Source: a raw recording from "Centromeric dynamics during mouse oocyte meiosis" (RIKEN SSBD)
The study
A collection of confocal time-lapses of mouse oocytes in meiosis, on SUMO, PIAS ligases, Sgo2 and PP2A at centromeres, and on centromeric cohesion.

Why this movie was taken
It is one of several recordings of oocytes expressing a dominant-negative PIAS tethered to kinetochores as mNeonGreen-PIAS(dn)-Rec8f(nc)-CENP-C. By its name the Rec8 fragment is non-cleavable; sister recordings use a version that is, by its name, cleavable. Nobody chose this oocyte for what it shows. Left panel: fluorescence, maximum projection of 10 planes 2.6 µm apart; green is mNeonGreen on the fusion, magenta is H2B-mCherry (chromosomes). Right panel: transmitted light, middle plane only. 0.119 µm per pixel, 30 µm field. 147 frames about 6.02 min apart, 0 to 879 min, no printed clock; the stage at the first frame is not recorded. One frame is missing and black. Whole-field jumps are probably the microscope re-centring. Images are smoothed, gamma 0.8, with one fixed contrast per channel, so a weak channel can show mostly background; bleaching is uncorrected. Projection hides depth.

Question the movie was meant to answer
In an oocyte expressing the non-cleavable tethered fusion, how do the chromosomes and the green signal behave over the recording, if they change at all?

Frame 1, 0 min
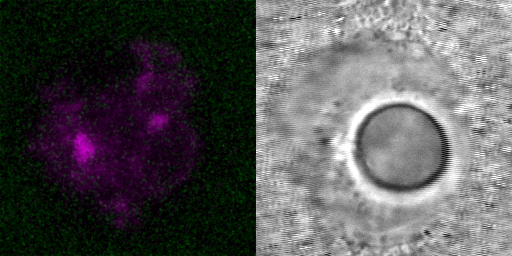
This is a fully intact mouse oocyte nucleus, the germinal vesicle, so the cell is still in prophase I arrest or has not yet left it. Transmitted light shows a smooth nucleoplasm about 23 µm across, bounded against granular cytoplasm and holding one refractile nucleolus about 10 µm wide. H2B-mCherry marks decondensed chromatin spread through the nucleus, with a few dense clumps, probably clustered pericentromeric heterochromatin; one lies beside the nucleolus. No individual bivalents are resolved.

In other work, CDK1 activation breaks down this nucleus, chromosomes condense and a spindle aligns the bivalents. At anaphase I, separase cleaves Rec8 cohesin along the arms, while Sgo2-PP2A protects centromeric Rec8 so that sister chromatids stay paired until meiosis II (PMC5612927). PIAS ligases attach SUMO to target proteins.

Here CENP-C should tether dominant-negative PIAS to kinetochores. The Rec8 piece probably serves as a separase-sensitive linker in the cleavable version; the non-cleavable one should keep PIAS(dn) in place through anaphase, if anaphase comes. The mNeonGreen channel shows no centromeric foci. Its faint haze is less than half as strong over the nucleus as over the cytoplasm, so the nuclear envelope probably keeps the fusion out, although cytoplasmic autofluorescence could add to the difference.

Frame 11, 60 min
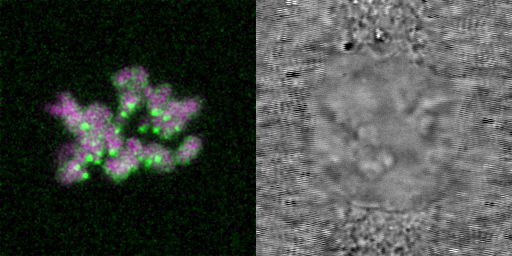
The oocyte has left prophase arrest and entered prometaphase I. The nucleolus deforms by 18 min, and the nucleus still has a crisp edge at 24 min; by 30 min only a nucleolar remnant is left and that edge has blurred, placing germinal vesicle breakdown between 24 and 30 min. CDK1 activity probably drives this, along with the condensation that compacts the H2B-mCherry chromatin into stubby, partly separate bivalents by 60 min.

The mNeonGreen fusion shows no foci at 30 min but marks the first ones, presumably kinetochores, by 36 min and many by 42 min. Before breakdown the channel is about three times brighter over the cytoplasm than over the nucleus; at 30 min the former nuclear space has nearly caught up. This supports breakdown letting a dilute cytoplasmic pool reach the kinetochores, over slow accumulation, though cell-cycle-regulated CENP-C binding may also help. Weaker fusion signal also coats the arms, increasingly by 60 min; bright H2B gave none at 30 min, so bleed-through is unlikely.

Many foci now face a chromosome-free centre with arms outward, probably around an unlabelled microtubule mass, as in other oocytes' early spindle assembly.

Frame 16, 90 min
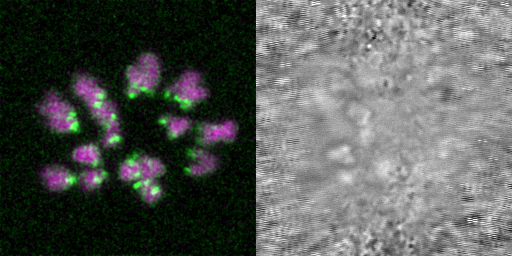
The bivalents are being spread into a ring, typical of prometaphase I before biorientation. The crowded group loosens steadily, with the clearest separation between 72 and 84 min, and by 90 min about a dozen separate or touching chromatin bodies surround a wider chromosome-free core. The whole set grows from about 18 to 23 µm across. Overlap in projection probably hides the rest of the expected 20 bivalents.

Most fusion foci still face the core, often as pairs on one bivalent, with arms pointing outward. In other mouse oocytes, microtubules push arms outward to form such a "prometaphase belt"; an enlarging unlabelled microtubule mass probably does so here. No metaphase plate is visible, and projection cannot show whether any bivalent is already bioriented.

The fusion's arm coat peaks near 66 min and has lost about a third of its signal by 90 min, while H2B brightness does not change and the foci stay bright. The arms are therefore losing fusion, perhaps as it redistributes to kinetochores; general bleaching alone should have dimmed the foci too, though the brightest are clipped. The cleared nuclear area also loses its remaining outline as granular cytoplasm encroaches.

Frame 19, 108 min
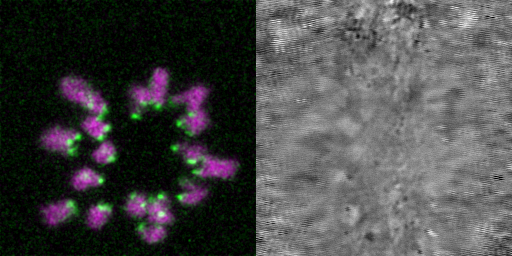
The bivalents continue to spread into an open prometaphase belt, and the set becomes rounder. Its narrower dimension grows from about 18 to 21 µm, mostly between 96 and 102 min, while the wider one stays near 23 µm. The chromosome-free core widens from roughly 5 × 6.5 to 7 × 9 µm, so the bivalents are moving out from the centre as well as apart from each other. An unlabelled microtubule mass probably pushes them, with chromokinesins on the arms as likely contributors in other oocytes.

Along one side, overlapping bivalents separate into a row, and about 15 bodies can now be told apart. Most fusion foci still sit at the inner ends, often paired, with arms pointing outward. The tethered PIAS(dn) has not visibly prevented this arrangement. If the belt is seen down the spindle axis, projection would hide biorientation.

The fusion's arm coat keeps fading, by about a further third since 90 min, beside persistent foci. No plate or chromosome separation is visible.

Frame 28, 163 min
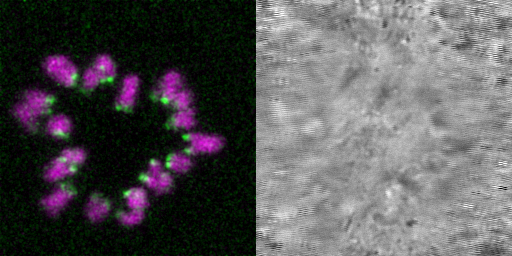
The bivalents remain in prometaphase I, but the belt has almost stopped growing. Those lining one inner edge move outward mainly by 120 min, joining a more open ring. The chromosome-free core widens from about 7 to 10 µm by 144 min, while the whole set grows only from 23 to 25 µm. Afterward the bivalents mainly shift past neighbours, and between 157 and 163 min one stretch of the ring flattens inward, making it less round. The unlabelled microtubule mass has probably reached a balance of forces or begun to reorganise.

Fusion foci still sit mostly at inner ends. Several bivalents hold two foci side by side across the end, notably a rod at 144 min, presumably homologous kinetochores both contacting the core. This gives no sign of stretching between opposite poles in the image plane, though depth is hidden.

About 136 min after nuclear breakdown the belt is still open. In other mouse oocytes it has been described 30-120 min after breakdown (PMC6680117), so this one is at or slightly past the usual end, too small a difference to show that PIAS(dn) delays congression.

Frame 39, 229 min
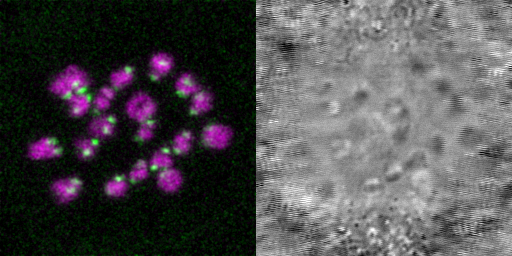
The prometaphase belt is breaking up, and bivalents now occupy the formerly empty core. The change begins by 175 min, when part of the ring extends inward. Two bivalents lie in the centre at 187-193 min, and more are inside it from 205 min. The set stays about 24-26 µm long but narrows across, from about 22 to 17 µm by 229 min, so it is filling and flattening rather than congressing onto a tight plate. The unlabelled microtubules are probably changing from a pushing mass into a spindle that bivalents can enter. A tilting spindle that projects bivalents from other depths over the core is also possible, and would explain the narrowing.

About 19 bodies are now distinguishable, close to the expected 20 bivalents, so homologues have probably not separated early. The fusion foci persist but no longer mostly face one centre. Some small bivalents carry foci at opposite ends, as expected if they are bioriented, while a larger central one holds both at the same end at 187-193 min. Their axes share no common direction, so alignment is still incomplete, or the spindle is seen nearly end-on.

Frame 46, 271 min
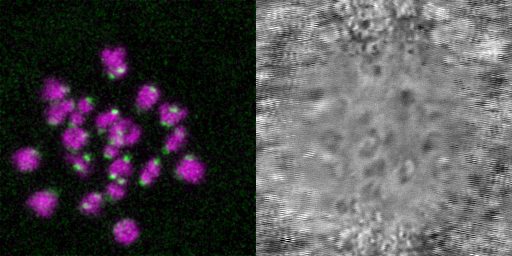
The oocyte is still in prometaphase I, and its bivalents have sorted into a round, filled array instead of a tight plate. Between 229 and 253 min one large bivalent leaves a crowded cluster and another leaves the opposite edge, both moving outward, so the narrower dimension grows from about 18 to 23 µm while the longer stays near 23-24 µm. From 259 min the inner bivalents crowd toward the centre.

Large bivalents now sit mostly outside and many small ones inside. In other cells, microtubules push harder on longer arms, so an unlabelled spindle probably does this here; a plate viewed end-on would look similar. Against a purely end-on view, an inner rod holds fusion foci at opposite ends from 259 to 271 min, suggesting stretch in the image plane.

About 20 bodies are distinguishable, supporting intact homologue pairing. Foci persist; their dimness on some outer bivalents may be tilt or depth. Roughly 245 min after nuclear breakdown, incomplete alignment does not yet indicate a PIAS(dn) effect.

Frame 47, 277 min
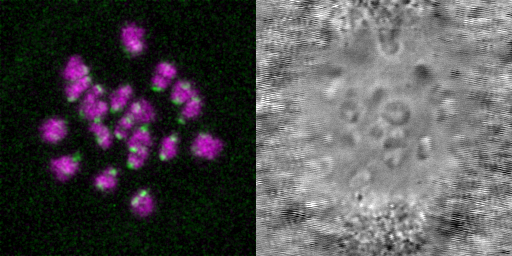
The bivalents remain in prometaphase I, and several inner ones are being stretched individually before they share one axis. The upper-outer bivalent that looked round at 271 min is now a two-lobed rod with a bright fusion focus at its lower end. A few small inner rods, including the two stacked near the centre, carry foci at opposite ends, as expected if homologous kinetochores are pulled toward opposite poles of an unlabelled spindle lying at least partly in the image plane. Their orientations still differ, and they are no more parallel than at 271 min, so the spindle is probably still settling into one bipolar axis, or is tilted. Even so, stretching seen in the plane makes a purely end-on plate less likely.

The large outer bivalents lag. The lowest shows two foci side by side on its inward face, so it is probably not yet bioriented. Apart from a field jump, two outer bivalents move inward by about 1 µm, too little to call congression. Homologues remain paired, so kinetochore-tethered PIAS(dn) has not visibly prevented stretching of these bivalents.

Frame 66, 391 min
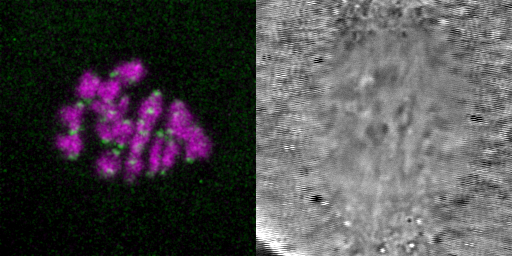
The bivalents are congressing into a broad metaphase-like band on an increasingly evident bipolar spindle. Between 289 and 313 min the inner bivalents turn into parallel rods, many with fusion foci at opposite ends, as expected when homologous kinetochores are pulled apart. The shared axis then rotates by about 30°, mainly after 361 min, and by 373-391 min faint fibres in transmitted light run nearly parallel to it, probably spindle microtubules.

The large outer bivalents arrive last. One left far out on the poleward side at 313 min closes its gap gradually and joins the group by 391 min, while another at the edge now has foci at both ends. Along the spindle axis the set shortens from about 25 to 14 µm, whereas its width across the axis stays near 18-20 µm, so the change is poleward bivalents coming to the equator rather than general shrinkage; spindle tilting may exaggerate this in projection.

No homologues visibly separate and foci persist. About 6 h after nuclear breakdown, kinetochore-tethered PIAS(dn) has not blocked congression, although the band remains loose.

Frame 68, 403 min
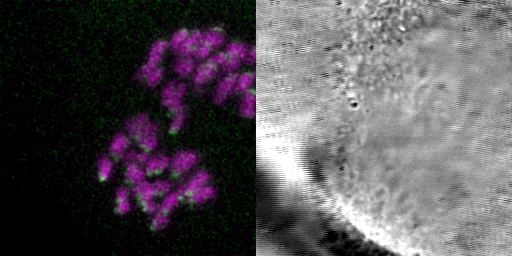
The oocyte enters anaphase I, and its homologues segregate. At 397 min the set has lengthened along the spindle axis to about 19 µm, and many bodies, now more than 20, carry fusion foci at their outer, poleward ends. By 403 min two groups lie roughly 14 µm apart, the upper one cut by the field edge. Within 12 min, then, cohesion along the arms has been lost, probably because APC/C activation released separase to cleave endogenous Rec8, about 6.2 h after nuclear breakdown and without a tight plate.

In the group nearer the cortex, foci lead and arms trail, as expected when kinetochores are pulled poleward. Some chromosomes there show two adjacent foci on that face, consistent with sisters still joined and co-oriented. One elongated body trails in the gap, perhaps a laggard.

Foci persist, as a non-cleavable linker predicts, though they look weaker in the upper group, possibly through depth. Tethered PIAS(dn) has not blocked homologue separation.

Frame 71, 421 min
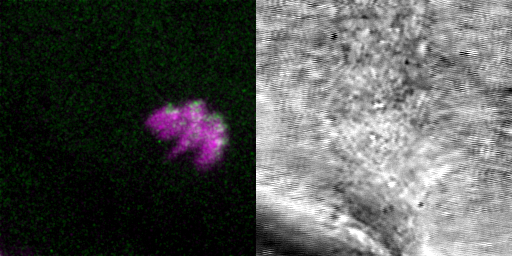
The homologue sets complete anaphase I separation, and the set deeper in the oocyte compacts toward telophase. The gap between set centres grows from about 14 to 19 µm by 409 min and at least 23 µm by 415 min; at 421 min only a trace of the cortical set remains in view. This probably combines spindle elongation with poleward pulling; straight fibres span the gap at 409 min, as expected of midzone microtubules.

The elongated body in the gap at 403 min probably joins the cortical set: a similar body trails it at 409 min and sits at its inner edge by 415 min. That fits a transient laggard, with no persistent bridge visible.

The inner set shrinks from about 12 to 9.5 µm across between 409 and 421 min, and its chromosomes merge into a curved mass. Fusion foci line its poleward rim, so PIAS(dn) persists there; their weakness at 403 min was probably depth. The cortical set reaches or passes the former cell edge and the cortex distorts, suggesting polar-body extrusion, though no complete polar body is resolved.

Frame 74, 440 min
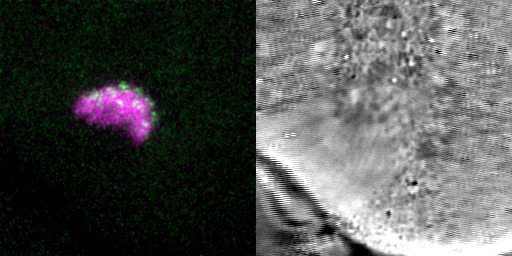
The oocyte-retained chromosomes have stopped moving apart within the set and are packing into a smooth telophase I crescent, so the oocyte is probably completing meiosis I. The set's width holds near 10 µm. The change is in its outline: one arm still trailing from the inner face at 427 min is drawn in by 433 min, and the ragged gaps fill by 440 min, probably as neighbouring chromosomes cluster once spindle pulling wanes. H2B-mCherry shows no dispersal or visible nuclear outline.

Fusion foci stay on the convex, poleward rim, looking more discrete from 433 min, so PIAS(dn) remains at kinetochores after homologue separation, as a non-cleavable linker predicts. Crowding and projection hide whether each chromosome keeps paired sisters.

Between the crescent and cortex lies a smoother, granule-poor zone with faint streaks, probably spindle remnant. Curved boundaries outside the oocyte at 440 min could belong to a polar body, but no chromatin is visible there, so extrusion remains unproven.

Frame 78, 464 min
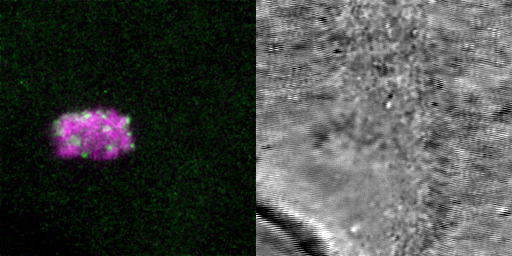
The oocyte's chromosomes are losing the one-sided arrangement left by anaphase I while staying packed in one smooth mass, as in the short interkinesis between the two divisions. The concave inner face fills gradually between 446 and 458 min. By 464 min the crescent has become a blunt block, still about 9.5 µm wide but now about 6 µm deep. About 40-80 min after anaphase I, other mouse oocytes also hold their chromosomes most tightly together and partly decondense them (PMC6680117); the merged outlines here fit that state, although crowding alone would look the same.

Fusion foci line mainly the poleward rim until 458 min, then also appear across the mass and on its inner face at 464 min. As old spindle pulling wanes, kinetochores may be turning in new directions while microtubules reorganise. Because the switch is seen in one frame, rotation of a curved set bringing its poleward face into view is an equally good explanation.

Transmitted light shows no nuclear outline, consistent with skipping a full interphase. PIAS(dn) stays on kinetochores, but sister separation cannot be judged. The set remains roughly 13 µm from the cortex, and polar-body extrusion is still unproven.

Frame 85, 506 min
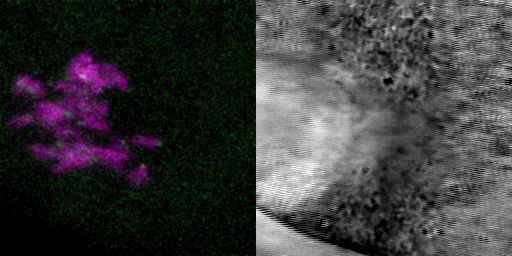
The oocyte's compact chromosome set opens up as it enters prometaphase II, probably because new microtubules capture the chromosomes and carry them toward both poles. The block holds at 470 min, then draws out into an oblique band about 15 µm long by 482 min. By 494 min it has scattered over at least 20 × 14 µm into discrete bodies, some beyond the field edge. At 500-506 min many are rods lying roughly parallel to faint streaks in granule-poor cytoplasm, perhaps spindle fibres, but no tight metaphase II plate forms. About 85-95 min after anaphase I, such scatter is expected: in other mouse oocytes chromosomes then move in parallel toward the poles, a few as far as 15 µm (PMC6680117).

The dark-rimmed, rounded body indenting this region is probably the first polar body, and a spot of H2B-mCherry lies within it at 488 min. Its sharp rim is lost by 494 min, most simply by moving out of the focal plane. Re-fusion is unlikely to explain the scatter, because the scattered set carries only about 0.6 of the H2B signal present before anaphase, near the half expected of one set.

Small fusion foci remain, some paired at 500 min, but dim from 476 to 506 min as the mass opens; loss, bleaching and reduced overlap in projection cannot be separated. Separation of sisters is not established.

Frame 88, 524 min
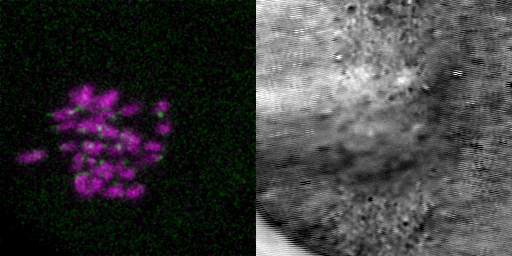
The oocyte's chromosomes are gathering into a looser, prometaphase II-like array, probably as microtubules organise them along a shared axis. The main group contracts from about 18 × 16 µm to 14 × 13 µm, while blurred clumps resolve into short bodies, many lying roughly parallel to faint streaks in transmitted light that may be spindle fibres. They still occupy several tiers along that axis, so this is not a metaphase plate. One body protruding at the edge at 518 min stands apart by 524 min, perhaps not yet captured or pulled toward a pole.

Roughly 25 chromatin lumps can be counted where a normal oocyte set would hold 20 sister pairs, but the count cannot show extra bodies: split arms and overlap inflate it, and intact bivalents earlier in this oocyte are over-counted to a similar degree. The total H2B signal still fits a single set.

The fusion foci are a little sharper from 512 min, at ends of some bodies and near the middle of others, so part of their dimming at 506 min was probably depth or focus. They remain only about half as bright as in the compact set before it opened, so some loss or bleaching cannot be excluded. PIAS(dn) nevertheless remains on kinetochores.

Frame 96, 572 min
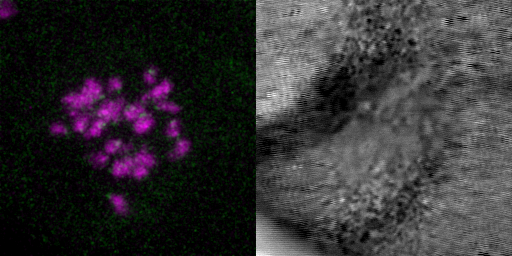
The oocyte's chromosomes fail to hold a metaphase II plate, and the gathering noted at 524 min proves temporary. The set tightens to about 13 µm at 530 min, spreads to about 20 µm by 548-554 min, with single chromosomes out toward both ends of the shared axis, then regroups to about 14 µm by 566 min. By 572 min it loosens again: a gap divides it and one body lies several micrometres away. In other mouse oocytes chromosomes are aligned about 150 min after anaphase I (PMC6680117), near 550 min on this clock, so this one is becoming late.

Rods and transmitted-light streaks both tilt by roughly 20-30° through 554 min, so the unlabelled spindle is probably turning while its chromosomes shift along it. Unstable attachment is the likely cause, as expected of single sisters that cannot biorient; an immature spindle could also explain it. Most of the bodies standing apart at 548-560 min each hold only about 2-4% of the set's H2B, whereas isolated bivalents held about 6% of theirs, which favours single sisters for some of them.

Chromatin at the field corner from 560 min lies outside the spindle region in a separate smooth area, so it probably belongs to the polar body. Small fusion foci persist, so PIAS(dn) remains at kinetochores, but sister pairing is unresolved.

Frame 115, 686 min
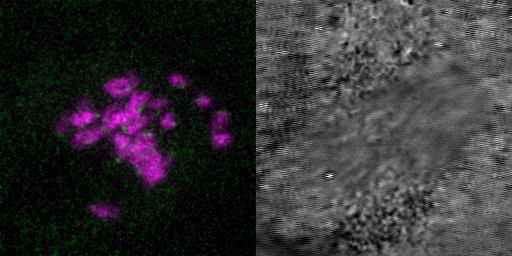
The oocyte's meiosis II spindle becomes clearer, but only some chromosomes hold its equator. Until 626 min chromosomes stay loosely spread, with singles out on several sides. From 650 min an oblique band forms, and by 686 min it is about 12 µm long and lies roughly across streaks, probably spindle fibres, in a widening granule-poor zone. This resembles a partial metaphase II plate.

Outliers do not settle: two on the far side of the band at 650 min are no longer apart there at 668 min, while at 686 min about four arc around one end of the streaks and one sits toward the other. That fits unstable attachment and shuttling rather than anaphase II, as no two sets part.

Some outliers carry one resolvable fusion focus, notably at 590 and 626 min, as expected of single sisters, though close pairs could blur together. Their size points the same way: at 650 min five separate bodies each hold under 3% of the set's H2B, whereas in a set of 20 sister pairs only the very smallest should be so light. Depth between planes could dim some. Weakened centromeric cohesion from PIAS(dn) is one possible, untested cause. PIAS(dn) foci persist, faintly.

At least two chromatin bodies lie beyond the cortex at 608 min, favouring a polar body.

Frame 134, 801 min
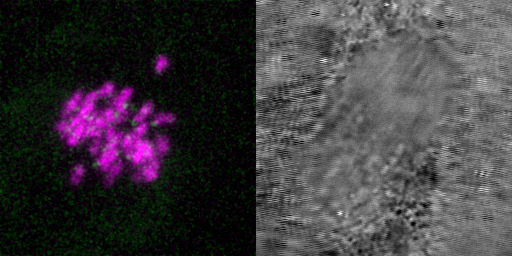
The oocyte remains in a meiosis II state without anaphase II, with most chromosomes now around the spindle equator but no stable, complete plate. The broad scatter at 704-722 min, where many separate rods already run parallel, gathers by 747 min into an oblique band about 15 µm long. That band persists to 783 min and lies across the transmitted-light streaks, probably spindle fibres. By 801 min it is a thicker block, about 14 × 12 µm.

Outliers become fewer but are not eliminated: singles lie on both sides of the band at 747 and 783 min, and one sits about 5 µm away along the streaks at 801 min. Individual chromosomes cannot be traced between these times, but unstable attachment and shuttling fit best. About 6.6 h after anaphase I, an immature spindle is a weaker explanation; in other mouse oocytes a metaphase II plate has formed by then.

Faint PIAS(dn) foci persist. Separated sisters remain plausible, but crowding prevents proof.

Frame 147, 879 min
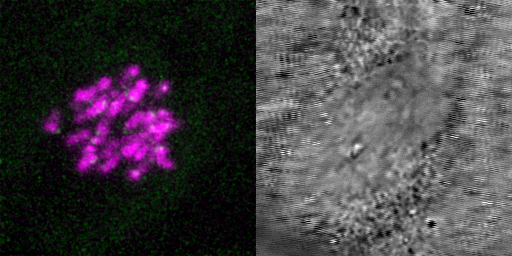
The oocyte ends in a meiosis II state in which the spindle gathers its chromosomes but cannot hold them at the equator. They form an oblique band about 15 µm long at 813 and 843 min, loosen from 855 min and spread to about 16 × 17 µm by 867 min, as separate rods parallel to faint probable spindle fibres. By 879 min they make a rounder, open array; spindle tilt may contribute. The trend toward fewer outliers at 801 min does not last: one stays apart from 855 to 879 min, and another lies about 4 µm off at 867 min.

No two sets part, as expected of metaphase II arrest without fertilisation. Poorly held single sisters remain the likeliest cause of the scatter, but pairing is unresolved.

Faint kinetochore foci remain, clearest at 843 min. Thus PIAS(dn) persists from just after nuclear breakdown to about 8 h beyond anaphase I, without blocking homologue separation. Whether it causes the later misalignment needs the cleavable controls.

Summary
The oocyte dismantles its prophase nucleus between 24 and 30 min, and H2B-mCherry chromatin condenses into bivalents. The fusion, apparently kept out of the nucleus until then, reaches presumed kinetochores by 36-42 min. Unlabelled microtubules probably push the bivalents into a prometaphase belt, clearest at 90-163 min, which fills in by 229 min. Between 289 and 313 min inner bivalents become parallel rods with foci at opposite ends, as expected of biorientation; by 391 min they form a broad, loose band.

Homologues separate at 397-403 min, about 6.2 h after nuclear breakdown, probably when separase cleaves endogenous Rec8 on the arms. The sets reach at least 23 µm apart by 415 min, and the retained set stays packed as a smooth mass from 440 to 476 min, fitting interkinesis.

The retained chromosomes scatter by 494 min, as expected on entering prometaphase II. They then gather and loosen repeatedly, forming bands around 686, 747-783 and 813-843 min, but end as an open array at 879 min, without anaphase II. A polar body is likely: chromatin lies in a separate rounded body at 488 min and beyond the cortex at 560-638 min.

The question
The movie answers this partly. It shows clearly that chromosomes condense, congress loosely and complete homologue separation (60, 313, 391, 403-421 min), then fail to hold a stable meiosis II plate (524-879 min). The mNeonGreen fusion marks foci from 36-42 min, and remains on leading kinetochores at 403-421 min and, more faintly, into meiosis II (524, 843, 879 min). Its weaker coat on the arms peaks near 66 min and fades steadily through prometaphase I.

Persistence through anaphase fits a non-cleavable linker, but new fusion could also reload. Bleaching and depth prevent reading the dimming as loss. Sister pairing is unresolved and SUMO was not measured. Two sibling oocytes with the same fusion (L4, L17) also divide, at about 375 and 395 min, but gather their meiosis II chromosomes into tighter bands, about 14-15 × 9-12 µm for long stretches, with fewer outliers; so the wide scatter here is not a uniform effect of the fusion. Of three oocytes with the cleavable fusion, two (L29, L45) end still in meiosis I and one (L30) divides at about 482-494 min, after which the field mainly follows what looks like its polar body. None gives a meiosis II control, so PIAS(dn) cannot be named as the cause.

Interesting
1. Meiosis II chromosomes may include separated sisters. Bodies standing apart hold a median of about 3% of the set's H2B, against about 6% for isolated bivalents, with up to five under 3% at once (650 min), and some carry one resolvable focus (590, 626 min). This could mean weakened centromeric cohesion; confidence is moderate, because small chromosomes may be the ones that stray and depth can dim them. Total H2B, about 0.6 of the pre-anaphase value, argues against a returned polar-body set. Chromosome spreads with kinetochore, Sgo2 and Rec8 staining, compared with the cleavable fusion, would test it.

2. The fusion reaches kinetochores within 6-12 min of nuclear breakdown, just as its haze evens out between cytoplasm and former nucleus. A cytoplasmic pool probably gains access. The arm coat then fades without any change in H2B, perhaps by redistribution. The timing is secure, the mechanism likely but unproven, since autofluorescence adds to the cytoplasmic signal. Photobleaching recovery and a nuclear-targeted fusion would test it.

3. Large bivalents stay outermost (271 min) and align last, yet anaphase I begins without a tight plate. Arm-dependent pushing could explain the first. For the second, other work finds that rare misaligned bivalents do not stop the first meiotic division (PMC3898714), so no defect need be assumed. The pattern is fairly clear, the cause uncertain. Tubulin and Mad2 imaging, with chromokinesin depletion, would test both.

